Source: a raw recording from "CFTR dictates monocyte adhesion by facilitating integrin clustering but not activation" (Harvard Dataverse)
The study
The authors ask how the chloride channel CFTR, mutated in cystic fibrosis, affects integrin-dependent adhesion of monocytes. Flow-chamber recordings were made on three experiment days, with or without the chemokine CCL2 and with 0, 10 or 50 µM CFTR inhibitor.

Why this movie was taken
It is one of many short 'Adherence' fields, here from 14 September 2022 with no inhibitor and no CCL2 (the latter inferred from folder and sheet labels). 'Adherence' names the assay, not the behaviour of each cell. The source of the monocytes is not recorded for this assay; other folders use human blood monocytes. The paper describes a chamber coated with P-selectin and ICAM-1. Greyscale is transmitted light with DIC-like relief; nothing is labelled, so integrins cannot be seen. Dark bands at top and bottom appear to be channel walls. Flow runs right to left (inferred). Single field, 512 x 512 px, about 0.97 µm per pixel (inferred); 30 raw frames, 0.1 s apart (inferred), 0 to 2.9 s, without registration or shading correction. Shear stress and time since flow began are unknown; cell density varies between fields.

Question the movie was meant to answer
Under flow, which monocytes stay in place and which move in this untreated condition, for comparison with CCL2 and CFTR inhibitor?

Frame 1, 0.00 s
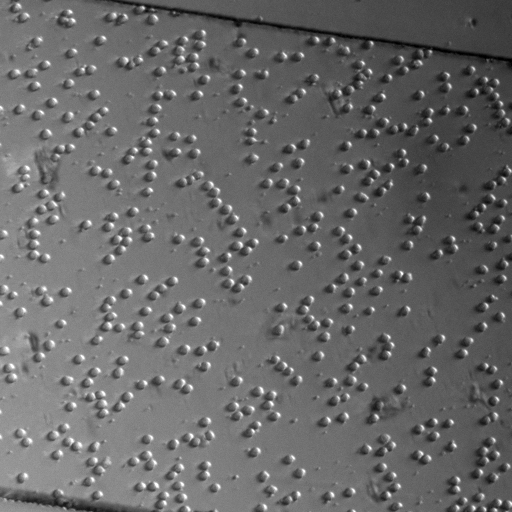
These monocytes lie on the floor of a flow chamber that imitates an inflamed vessel wall. P-selectin there would bind PSGL-1 on the cells through fast, short-lived bonds that let them tether and roll, while ICAM-1 would be the ligand for the β2 integrins LFA-1 and Mac-1. In leukocytes generally, integrins stay mostly bent and low-affinity until signals from chemokine receptors, or weaker ones from PSGL-1, extend them; firm arrest follows. CCL2 normally supplies that signal through CCR2. Without CCL2 or CFTR inhibitor, this field tests how much holding the cells manage at baseline, with CFTR function left intact.

Several hundred cells have settled or been captured between the channel walls. Nearly all are smooth and round, about 11 µm across, with no obvious flattening or spread lamella, so they have not progressed to the spreading that often follows sustained integrin adhesion. Roundness alone fits rolling, recent arrest or simple resting on the floor. Many cells sit in short strings and clusters, possibly because captured cells slow the local flow or snag passing neighbours, though chance crowding could contribute. One frame cannot separate held cells from rolling ones; displacement over the next three seconds will.

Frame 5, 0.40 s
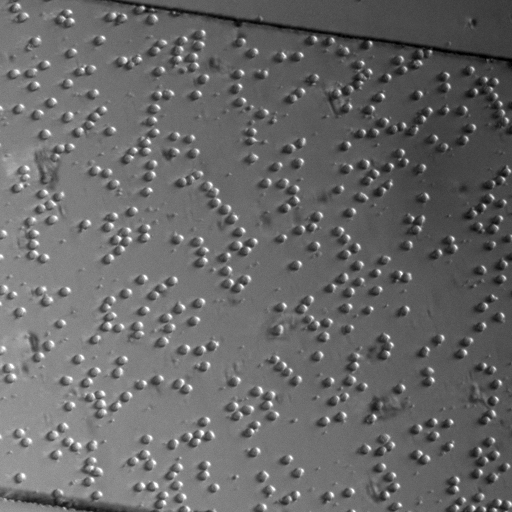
The monocytes are restrained by the chamber floor, but few have truly stopped: against channel walls and floor marks that stay fixed, about three quarters advance measurably in the inferred flow direction and almost none move back. The typical cell creeps only about 0.6 µm in 0.4 s, roughly 1.5 µm/s, while a handful slip 4–6 µm. Some slips are abrupt: one cell swings about 4 µm around a touching partner within 0.1 s while the partner barely moves, so grip differs between cells sharing nearly the same flow. This fits slow rolling on P-selectin bonds, with some cells held longer by selectin bonds or some active integrin. With shear unknown, weak flow and nonspecific friction remain alternatives.

Two out-of-focus cells, probably riding above the floor, join clusters near the lower wall. One comes into focus among its neighbours within 0.1 s; the other crosses about 17 µm past captured cells and is sharper at the end. This supports the snagging suggested earlier, at least for these clusters, though PSGL-1–L-selectin contacts between cells are only a possible mechanism.

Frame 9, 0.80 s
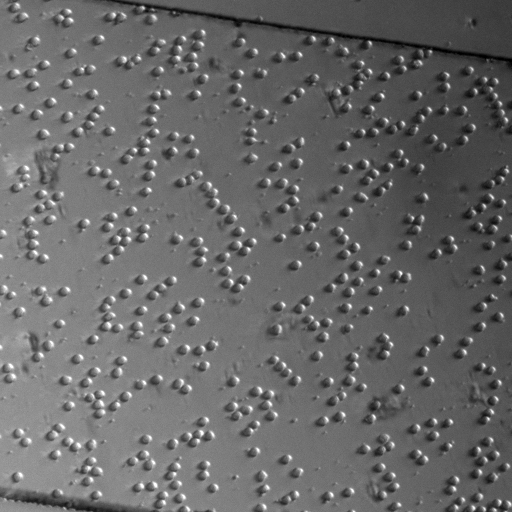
Most of the population keeps creeping under the flow rather than standing still, so its grip slows the cells without arresting them. The typical monocyte advances 0.5–0.6 µm in 0.4 s, roughly 1.5 µm/s, and only about three of some 450 move 4–6 µm. Such slow one-way motion fits floor bonds that break and re-form in turn.

In a touching pair toward the lower wall, one cell slides nearly 6 µm, over half of it in the first 0.1 s, while its partner barely moves, opening their contact. Its weaker hold probably lies largely in its own bonds with the floor, and touching a better-held neighbour is not always enough to snag it. Elsewhere, a creeping cell closes on a nearly stationary neighbour, a way that slow movement could feed the clusters.

I see no clear new capture or detachment, and the cells remain round. Slow motion alone cannot separate selectin rolling, with or without some active integrin, from weak flow over a nonspecifically sticky floor.

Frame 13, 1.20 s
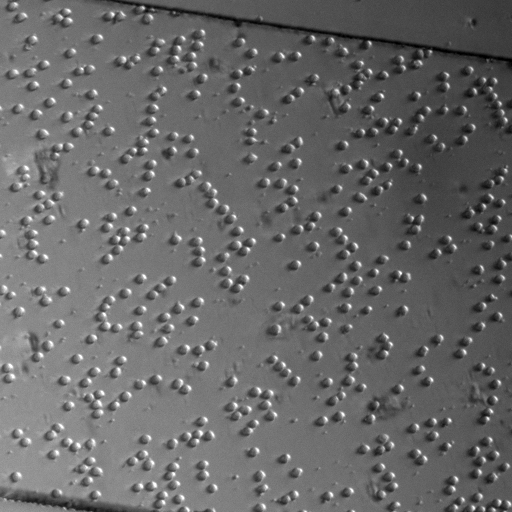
One monocyte near the upper channel wall abruptly loses its hold, jumps and is caught again, while most of its neighbours keep up their slow creep. It advances only slowly until 1.0 s, then covers about 10 µm downstream in 0.2 s, roughly 50 µm/s and far faster than the creeping cells. It comes back into focus close beside or touching a slow-moving cell. A small knob on its surface lies on its downstream side before the jump and on its upstream side afterwards, so the cell probably turned over as it went. In rolling neutrophils, one breaking tether causes just such a forward microjump (PMC4928115). The stop here fits new floor bonds or snagging by the neighbour; whether it holds is not yet known. Its elongated blur at 1.1 s fits fast motion or a brief lift, but a passing cell knocking it loose is also possible.

A second cell, in a cluster on the upstream-facing side farther down the channel, slips about 8 µm, most of it within 0.1 s, and others close 3–4 µm on partners. Downstream movement thus continues to tighten cell strings. A seemingly stationary cell is therefore not necessarily integrin-arrested.

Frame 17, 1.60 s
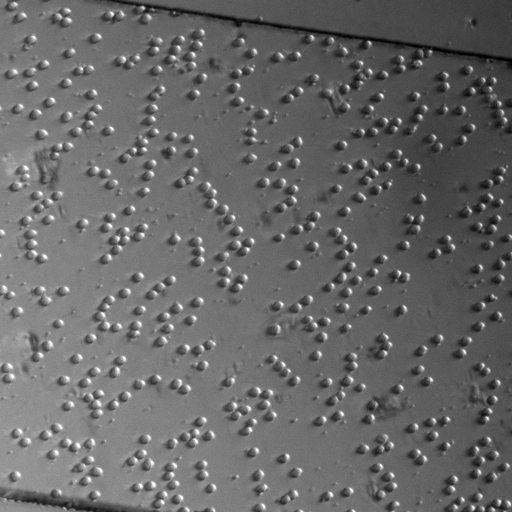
The monocytes go on creeping as a population, with no clear capture or detachment and no jump as large as the earlier one. The typical cell again advances about 0.6 µm in 0.4 s, almost always in the inferred flow direction, while floor marks stay put; this is slow rolling or sliding rather than firm arrest. A few cells cover 4–6 µm, partly in short bursts.

Toward the lower wall, one of two close neighbours slides about 5 µm and widens the gap to its partner, which shifts only about 1 µm. Near the upper wall, a cell beside a surface mark advances about 6 µm, nearly 4 µm of it within 0.1 s, leaving its slower neighbour behind. These separations show that strings loosen as well as tighten, so contact with a slower cell is probably a weak, reversible brake.

Repeated short advances fit slow rolling on selectin bonds that turn over at the floor, although weak flow over a sticky surface could look similar. The slowest cells may hold through more selectin bonds or some active integrin; their round shape gives no sign of spreading.

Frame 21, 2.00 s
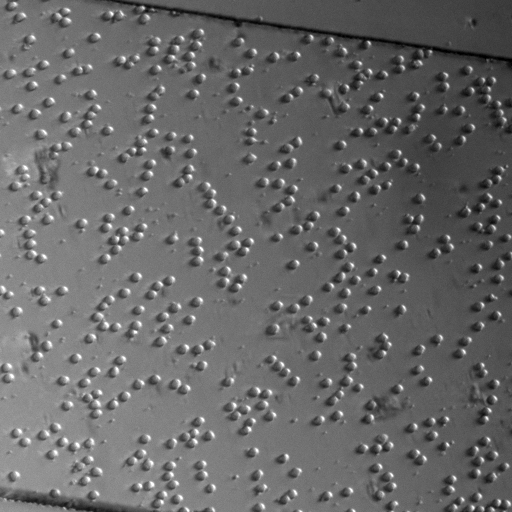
The monocytes keep their slow, uneven creep: the typical cell advances about 0.6 µm in 0.4 s, and none visibly joins or washes away. The quickest isolated cell, near the upper wall, covers about 7 µm, but it barely moves at first and takes more than 4 µm in the last 0.1 s, blurring as it goes; that fits the sudden failure of its last tethers and a quick recapture. Another, right of centre, drifts about 5 µm over several frames, more like steady turnover of selectin bonds. In a lower cluster, one cell slides about 4 µm while the cells touching it move much less, again suggesting that floor bonds, more than neighbours, set each cell's grip.

The long diagonal string near the centre stays together while its members creep about 0.5–2 µm downstream, one closing slightly on the cell ahead.

A motionless cell just upstream of that string carries a thin strand, about 10 µm long, on its upstream side, ending at a small spot. In neutrophils rolling on P-selectin at high shear, load-bearing membrane tethers 2–30 µm long trail behind the cell (PMC4928115). This strand lies on the right side for that role, but it does not change and could be attached debris.

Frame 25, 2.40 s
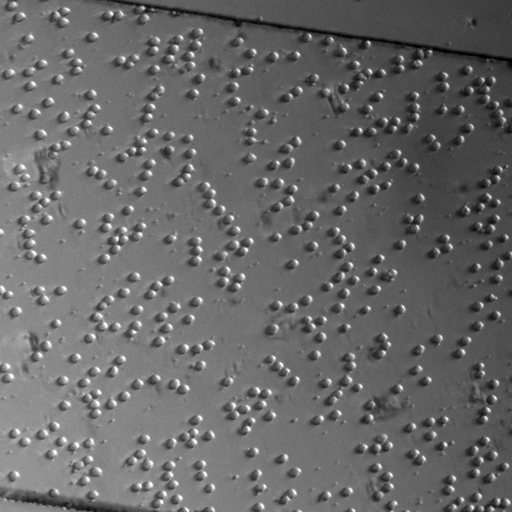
Two monocytes briefly lose their hold beside touching neighbours, while the majority keep creeping at about 1.5 µm/s. Right of centre, the upstream cell of a pair keeps its place until 2.2 s, blurs at 2.3 s and by 2.4 s has shifted about 15 µm, so that it overlaps its partner and is already mostly past it. The partner moves only 2–3 µm and keeps the small knob on its side, so the traveller went over it rather than knocking it away. Blurring then overlap suggests that its floor bonds failed and flow tipped it up over the other cell. Whether cell-cell bonds hold it there, or it will be carried off, is not yet clear.

In a pair near the upper wall, the upstream cell streaks at 2.1 s and within 0.1 s lies on its partner's wall-facing side, about 12 µm from its start, while the partner shifts only about 1 µm. It has probably pivoted around or passed over a better-held cell. Neighbours may therefore delay loosened cells, as well as snag arriving ones.

Elsewhere a few cells creep 3–5 µm, consistent with selectin bond turnover. Neither released cell had firmly arrested; weak selectin tethering or nonspecific sticking could explain their earlier slowness.

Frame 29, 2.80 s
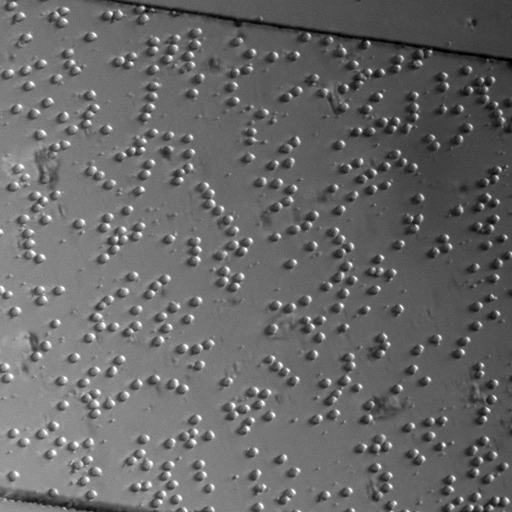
The monocytes that lose their grip this time are recaught within about a cell diameter. Right of centre, the cell seen riding over its partner now lies on the partner's downstream side, in focus and against another cell, so it was not carried off. Floor bonds, neighbour contact or both could have stopped it.

In a string nearer the upper wall, the overlapping upstream cell stays put until 2.6 s, then moves about 6–7 µm within 0.1 s to its partner's wall-facing side and holds there through 2.8 s. The partner hardly moves, so the loosened cell probably pivoted around or slipped over it as its own tethers failed. The middle cell of a row of three beside the long diagonal string does much the same at 2.7 s, blurring as it passes its downstream neighbour. Three such passages in this field suggest that a slower neighbour delays a loosened cell without stopping it.

A few cells elsewhere advance 4–7 µm; most creep only 0.5–1 µm, and I see no washout. Without CCL2 or inhibitor, the floor therefore slows nearly every cell but arrests few, consistent with selectin turnover. The steadiest cells may use active integrin, but three seconds and round shape cannot establish that, and nonspecific sticking remains possible.

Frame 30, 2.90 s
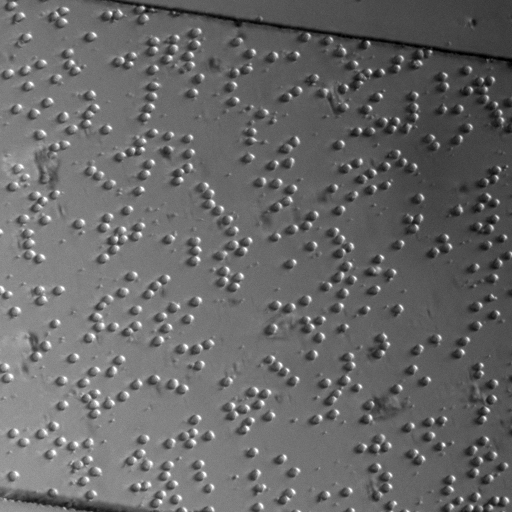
The monocyte that passed over its partner right of centre is probably losing its hold again as the recording ends, while the rest of the population creeps on. The former partner stays sharp and in place, with a few micrometres now open behind the traveller. The traveller, pressed against the next cell downstream, suddenly turns pale and out of focus and partly overlaps that cell, while shifting only about 1–2 µm. It has therefore probably tipped or lifted off the floor as its new tethers failed, with flow pushing it against a second, better-held neighbour. A similar blur preceded its first passage, but whether it will climb this cell, be recaught or be washed away is unknown.

Elsewhere, movement in 0.1 s stays within about 2 µm, with no new capture or washout; one cell advances nearly 2 µm and widens the gap to the neighbour behind it. Over three seconds without CCL2 or inhibitor, nearly all cells therefore crept, and a few slipped about a cell diameter before being slowed again. This fits reversible selectin tethering, possibly with some active integrin in the steadiest cells, though nonspecific sticking remains possible. CFTR's contribution can be judged only against the inhibitor fields.

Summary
These monocytes appear to be slowed by many weak, renewable attachments. P-selectin bonds to PSGL-1 would break and re-form under flow, whereas firm arrest would need activated β2 integrins, normally promoted by CCL2. Neither molecule is visible here.

Nearly the whole population creeps: of about 380 cells followed throughout, the typical cell advances 5.5 µm between 0 and 2.9 s, roughly 1.8 µm/s, about three quarters advance 3–9 µm, and floor marks and walls stay fixed. On top of this come sudden slips. Two out-of-focus cells join clusters by 0.4 s. Near the upper wall, one cell jumps about 10 µm at 1.0–1.2 s, apparently turning over, and afterwards stays beside its new neighbour. From 2.1 s, loosened cells pass over or around neighbours; one crosses its partner in a 15 µm step at 2.3–2.4 s and looks loosened again at 2.9 s, against the next cell. The cells stay round, with no clear spreading or washout.

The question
The movie answers this well for motion. Comparing 0.00 with 2.90 s, only about eight cells (2%) stay within 1 µm, including several in the upper middle of the channel; most creep less than a cell diameter; a few slip or jump about one diameter. Movement runs along the walls, supporting the inferred flow direction. One neutrophil study counted a cell as firmly adherent only below 10 µm in 1 min (PMC9692129); at 1.8 µm/s nearly all these cells would fail if they kept moving. Baseline holding is slow rolling or creeping, with arrest rare.

Other fields from the same day frame this. Two more untreated fields creep alike (typical cell about 7 µm in 2.9 s), as does one with 50 µM inhibitor and no CCL2 (6 µm). In a CCL2 field, 86 of 96 followed cells stay within 1 µm while a few still travel 12–21 µm, so flow is present; one CCL2 field with 10 µM inhibitor is similarly still. That fits CCL2 turning creeping into arrest, but single fields with unknown shear cannot show how many cells arrest or what CFTR contributes. Whether integrins, selectins or nonspecific sticking hold the cells is also not visible.

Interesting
1. Loosened monocytes climb over or pivot around better-held neighbours and are slowed again (2.1–2.8 s). Neighbours may act as temporary brakes, through L-selectin–PSGL-1 contacts or disturbed flow, but the effect on steady creep is small: touching cells advance almost as far as isolated ones (5.3 against 6.2 µm, few isolated). I am fairly confident of the passages, but not of the mechanism. L-selectin blockade, lower cell density and faster imaging would test it.

2. Three motionless cells lie close together in the upper middle, among small fixed specks, while cells nearby creep. Patchy ligand, debris or surface damage could set grip as much as cell state does. Confidence is low, since few cells are involved. Compare displacement maps with labelled P-selectin and ICAM-1, and repeat on uncoated floors.

3. One of these motionless cells carries a thin strand on its upstream side, unchanged throughout. It could be a load-bearing membrane tether, like those of rolling neutrophils (PMC4928115), but attached debris is equally plausible. Confidence is low. A membrane dye, PSGL-1 blockade and stepped shear would show whether it is membrane and whether it lengthens or breaks under load.

